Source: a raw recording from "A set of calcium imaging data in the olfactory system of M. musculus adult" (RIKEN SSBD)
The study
The authors use in vivo two-photon GCaMP imaging in adult mice to compare activity during nasal airflow and during odors at several dilutions, in sensory neurons of the nose, their axon terminals in the olfactory bulb, and mitral/tufted cells.

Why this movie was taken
It is one trial of a series that also includes airflow-increase trials; it was not chosen for what it shows and may be uneventful. It films olfactory bulb glomeruli, with GCaMP (variant not recorded) inferred to be in mitral/tufted cell dendrites. The odor, amyl acetate 1:2000, is inferred from the file label; artificial sniffing, one cycle per 0.6 s, is also inferred. Stimulus times are not recorded; onset near 43 s is inferred from sampled trials of the series. Both panels show the same 505 x 24 µm strip. Top: fluorescence (gray). Bottom: blurred dF/F against the 36-41 s mean: black no change, red +30%, yellow +80%, white +150% or more, blue -25%, cyan -50%. 253 frames, each the mean of 3 scans, 0.111 s apart, cover 36.0-63.9 s of a 70 s recording. No motion or bleaching correction, so tissue shifts can mimic signal changes.

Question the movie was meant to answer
Does fluorescence in this strip change around the odor period, and if so when, where and in which direction?

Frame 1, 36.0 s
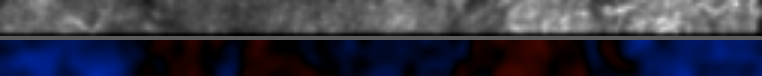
The strip crosses several olfactory bulb glomeruli, balls of neuropil where the axons of sensory neurons sharing one odorant receptor meet the apical tufts of mitral and tufted cells. GCaMP, probably in those tufts, reports dendritic calcium. In other work, sensory axons release glutamate that depolarises the tufts, directly and through external tufted cells, and calcium enters through NMDA receptors and voltage-gated channels. Periglomerular and short-axon cells provide inhibition, so a glomerulus can be driven above or pushed below its resting activity. Sensory neurons also respond to airflow itself, so each artificial sniff may deliver input without odor. The trial asks what dilute amyl acetate, expected near 43 s, adds to or subtracts from that background.

For now the tufts are in their pre-odor state. Resting fluorescence is uneven, brightest in fine, thread-like neuropil toward one end, which reflects dendrite density and indicator level as well as resting calcium. Both ends of the strip sit modestly below their own 36-41 s mean, while patches between them sit slightly above it. These shallow, opposed departures probably reflect ongoing activity, perhaps sniff-locked, with local tufts not all in step, though a single frame cannot separate that from noise or slight tissue movement.

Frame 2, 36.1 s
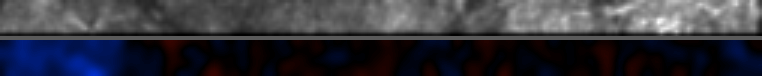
The tufts are still in their pre-odor state, but the two ends of the strip, both below their mean a frame ago, have parted. The bright, thread-like neuropil has returned almost to its 36-41 s mean within 0.11 s, while the dimmer opposite end stays below its own, slightly deeper in places. If calcium is the cause, one glomerular region may be receiving sniff-driven input while the other is between bouts or under periglomerular inhibition; a 0.6 s sniff cycle leaves room for such a quick rise.

The patches that sat slightly above their mean have mostly faded too. GCaMP usually takes longer than one frame to lose its signal, so that part is more likely noise or a small tissue shift, and movement could also explain the recovery among fine threads. The low signal at the dim end has lasted two frames, so single-frame noise explains it less well, but it is not yet evidence of suppression.

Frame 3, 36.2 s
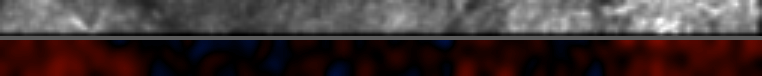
The tufts at the dim end have swung from clearly below their 36-41 s mean to modestly above it within 0.11 s, and the thread-like neuropil at the other end has continued its climb to above its own mean. Odor is not expected for about 7 s, so the likeliest drive is airflow: one artificial sniff exciting sensory axons, whose glutamate then raises tuft calcium. The bright end began recovering a frame earlier, so its glomerulus may receive sniff input sooner, as differing latencies among glomeruli in other work would allow. The neuropil between them stays near its mean in a shifting mosaic, probably noise, suggesting weaker drive there.

The dim end's low signal now looks more like the trough of a fluctuation than sustained inhibition. Its broad, same-sign rise argues against simple sideways slippage, but a focus shift could mimic it; recurrence every 0.6 s would favour sniff locking, though breathing or pulse motion can also be rhythmic.

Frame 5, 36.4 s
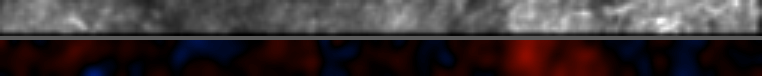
The rise in tuft calcium now centres on a different patch of neuropil, the compact, sharply bordered region next to the bright threads. It was near its 36-41 s mean at 36.2 s and climbed over two successive frames, though to less than +30%. Meanwhile the dim end stayed raised for one more frame before falling back, and the thread-like end faded earlier, with parts now slightly below its mean. This staggered order fits one sniff exciting glomeruli at different latencies, so the earlier suggestion of weaker drive between the ends may, for this patch, be later drive instead.

The patch's two-frame build-up and match to a visible neuropil border make it more credible as one glomerulus's tufts than random flicker. The ends' loss of signal within 0.1-0.2 s is quick for many GCaMPs, so movement or noise probably contributes there. With odor still about 7 s away, none of this is an odor response.

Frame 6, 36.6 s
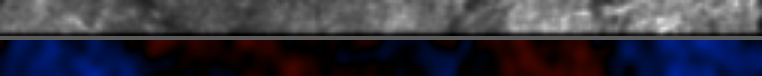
The tufts at both ends of the strip have dropped below their 36-41 s mean together, while the compact patch beside the bright threads stays slightly raised but is fading. Both ends were also low at 36.0 s, with slightly raised patches between them, so roughly this state has returned after about 0.6 s, the inferred length of one sniff cycle. That fits airflow-driven excitation of the tufts followed by a trough as sensory input pauses, perhaps deepened by periglomerular inhibition, with the patch's glomerulus running later than its neighbours. One repeat is suggestive, not proof of sniff locking.

The thread-like end went from near its mean to clearly below within a single frame, and its resting fluorescence dims too. A rhythmic focus shift could add to so quick a fall, but the tissue shows no matching sideways movement of more than a fraction of a micrometre, and the patch's continuing rise means the strip did not dim uniformly.

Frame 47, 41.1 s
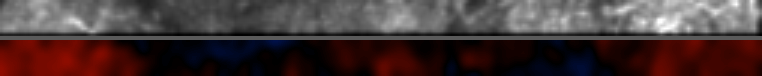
The tufts are still cycling around their pre-odor baseline, with no lasting gain or loss of calcium signal since 36.6 s. Both ends of the strip now stand clearly above their 36-41 s mean instead of below it, but this is the opposite phase of the same fluctuation. The cycle has repeated every 0.60 s throughout, matching the inferred sniff period, and the thread-like end leads the dim end by only about 0.05 s on average. Such steady repetition strengthens the case for airflow-driven glomerular input. At the dim end the rise takes about 0.2 s and the fall about 0.3 s, plausible for calcium entry and clearance, though rhythmic focus motion remains possible.

The compact patch does two things at once. It carries a small sniff-period rhythm, about 3% either side of its level and about 0.1 s behind the threads, which supports a weak, late airflow input. Slower rises, such as one of about 8% near 39.4-40.0 s, ride on top of it and fit irregular activity in its tufts, independent of the sniff. In the latest cycle it sat slightly below its mean. Odor is still about 2 s away.

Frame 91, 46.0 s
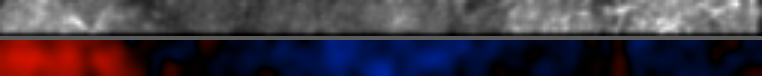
The glomeruli changed state abruptly at about 43.3 s, close to the inferred odor onset. Tufts at the dim end missed a sniff-locked rise and fell to an average of 20-29% below their 36-41 s mean; the next rise was stunted and also stayed below it. They recovered from about 44.7 s and now cycle to about +20%. Amyl acetate may first have reduced sensory drive or recruited inhibition there, but a brief airflow disturbance as odor switched on would look similar, especially as the thread-like end also had weakened rises around this time.

The neuropil between the dim end and the compact patch split in the same step. The half nearer the patch dropped by about 8% and lost its sniff rhythm almost completely, and both have lasted to 46.0 s; the half nearer the dim end dipped only until about 45 s. The compact patch has also stayed below its mean since onset. Loss of rhythm along with baseline suggests these tufts are losing airflow-driven excitation. Periglomerular or short-axon inhibition could do this too, though in other work tuft suppression usually came with less glutamate release (PMC8059884). So sudden a step argues against bleaching or slow focus drift.

One fine process beside the bright threads has stayed slightly raised since onset. A local response and a small tissue shift are both plausible.

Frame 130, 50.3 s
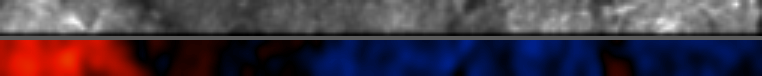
The strip's glomerular regions have settled into different states about 7 s after the inferred odor onset. At the dim end, successive sniff-locked rises have grown from about +20% to about +35%, and since about 48 s tuft calcium no longer falls below its 36-41 s mean between them, with troughs near +5%. Amyl acetate may be adding excitation to airflow input there, with calcium not fully clearing between sniffs.

The middle neuropil beside the compact patch stays about 9% below its mean with no detectable sniff rhythm, consistent with lost sensory drive or lasting inhibition. The compact patch is low too, though it drifted back to its mean for a moment near 48.5 s, so its tufts are less firmly held. The middle neuropil nearer the dim end remains around its mean.

The thread-like end again swings from about 8% below its mean to about 10% above, close to its pre-odor range, so its weakening did not last. The dim end now peaks about 0.15 s after it, compared with 0.05 s before odor, so the drive to the dim end's tufts has shifted later in the sniff as well as growing. The sharp border between the cycling threads and the lowered patch fits separate glomeruli and argues against uniform bleaching.

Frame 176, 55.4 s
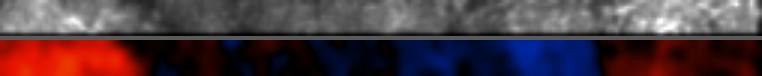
The tufts have held the divided state for another 5 s, to about 12 s after the inferred odor onset. At the dim end, each cycle still swings from roughly +5% to +40% without dropping below the 36-41 s mean. It rises within about 0.2 s and falls over about 0.3 s, as expected for rapid calcium entry and slower clearance under continuing sniff-locked drive. The thread-like end still peaks about 0.15 s earlier and dips below its mean between peaks, so it has gained little lasting signal.

The middle neuropil next to the compact patch stayed about 8% low with no sniff rhythm between two cycling neighbours, as if its airflow-driven input had been removed or fully countered. The compact patch is also low, wandering slowly by several percent with only a faint rhythm, and reached its deepest level, about 13% below its mean, just before 55.4 s. Steadiness beside strong rhythm argues against the whole field moving in and out of focus. In the last frame the middle neuropil has begun to lift, too little yet to call a change. Without recorded stimulus times, persistence cannot show whether odor is still present.

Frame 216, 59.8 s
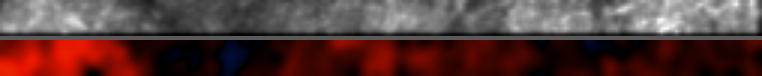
The divided state ended abruptly at about 55.4-55.5 s, with different regions reacting in opposite ways to what they had been doing. The dim end's tufts surged to an average of about +55% for two to three sniffs, their troughs filling to nearly +30%, then declined cycle by cycle to peaks near +30% with troughs back at the mean by 59.5 s. At the same moment the middle neuropil left its lowered state within about 0.2 s. It overshot its mean and regained a sniff rhythm slightly larger than before odor. The compact patch recovered more slowly, reaching its mean near 57 s, and now cycles from about 7% below to about 5% above it.

So sharp a joint reversal, about 12 s after the first step, looks like the stimulus ending. Odor withdrawal could release the middle tufts from inhibition or restore their sensory drive, with rebound. The dim end's burst could be an odor-offset response, of the kind found in about 2% of glomerular regions in other work with isoamyl acetate and other odorants (PMC3578271), or the mark of a brief airflow change. Neither can be confirmed here.

The dim end again follows the threads by only about 0.05 s, so its sniff timing has returned along with the middle's rhythm. A sudden reversal argues against bleaching or slow focus drift. A small dark spot at the dim end may still reflect slight tissue displacement.

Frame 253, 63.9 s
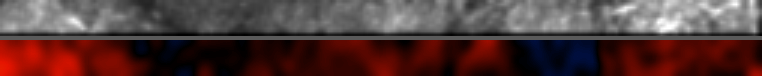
The dim end's tufts are back close to their pre-odor rhythm: their calcium signal again falls below its 36-41 s mean, to about -8%, then climbs to roughly +20%. The raised floor is gone, so any added odor excitation has probably ended or adapted while airflow-driven input continues, though the average over a cycle is still about 9% above baseline. The thread-like end also cycles and still leads slightly, which again fits differing glomerular latencies.

The compact patch is slightly below its mean in the latest cycles, by 2-7%, but it rose to about +8% near 62.1 s and averages within a few percent of baseline over the last 4 s. It wandered this much before odor, and its late sniff rhythm is at its earlier size, so lasting inhibition need not be invoked. The middle neuropil has not settled: it stays about 5% above its mean on average and cycles somewhat more strongly than before odor, as if sensory drive there is still enhanced after its low period, although slow focus drift could also raise its level.

This trial thus shows modest changes of opposite sign that began and ended as steps about 12 s apart, excitation at the dim end and suppression in the middle. Without stimulus times or repeats, neither can be firmly assigned to amyl acetate.

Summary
In olfactory bulb glomeruli, sensory axons release glutamate onto mitral/tufted dendrites, while periglomerular and short-axon cells inhibit the circuit. Tuft calcium, probably what GCaMP reports here, follows this balance.

From 36 to 43 s, tufts at both ends cycled around baseline every 0.60 s, probably driven by airflow, with the thread-like end about 0.05 s ahead; the compact patch and adjoining middle neuropil carried weaker rhythms. At about 43.3 s the dim end skipped one rise, stunted the next and fell to an average of 20-29% below its mean. In the same step the middle neuropil beside the patch dropped by about 8% and lost its rhythm. From about 44.7 s the dim end recovered. By 48-55 s it peaked at +35 to +40% with troughs near +5%, and lagged the threads by 0.15 s. The patch was lowered by about 4-13%, less steadily, and the threads changed little.

At about 55.4-55.5 s everything reversed. The dim end surged to about +55%, reaching about +70% locally, and the middle neuropil jumped above its mean and regained its rhythm. The patch returned to baseline near 57 s. By 60-64 s the dim end had largely, not fully, come back, while the middle stayed about 5% raised.

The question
Yes, fluorescence changes around the inferred odor period, with a sign that depends on place and time. The dim end falls at 43.3-44.6 s, rises from about 46 s, surges at 55.5-57 s and mostly reverses by 60-64 s. The middle neuropil beside the patch is lowered and loses its rhythm from 43.3 to 55.4 s, then overshoots. The compact patch is lowered over about the same time and ends within its pre-odor range. The thread-like end keeps cycling with little net change.

Two sharp steps about 12 s apart support a stimulus-linked event. A companion airflow-increase trial of the same strip also switched at about 43.6 and 56 s. Uniform bleaching does not fit, and in-plane shifts stayed within about 0.3 µm, though focus cannot be checked. Without recorded stimulus times or repeats, amyl acetate cannot be established as the cause.

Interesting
1. The odor trial runs opposite to increased airflow. In the airflow trial the dim end fell by about 30% and nearly lost its rhythm, while the middle, patch and threads rose. Here the dim end rises and the middle and patch fall. Odor may change each glomerulus's airflow response, but a drop in airflow during odor delivery could mimic part of this. I am confident of the contrast, with one trial each, and unsure of its cause. Recording nasal flow and running blank-odor trials would separate the two.

2. The dim end is suppressed before it is excited, and surges again about 12 s later as the middle is released. Onset suppression followed by an offset burst would fit odor switching on and off. Offset responses occur in other work but are rare (PMC3578271). I have moderate confidence that the surge marks the stimulus ending, low confidence that it is an odor-offset response. Varying odor duration would test it.

3. Sniff rhythm and baseline change together. The middle neuropil loses its rhythm while it is low, and the dim end is driven more strongly and about 0.1 s later in the sniff. Loss of sensory drive explains the first at least as well as lateral inhibition; in other work suppressed tuft calcium was nearly always accompanied by reduced glutamate signal (PMC8059884). Imaging glutamate or axon terminals alongside the tufts, and locally blocking GABA receptors, would decide.

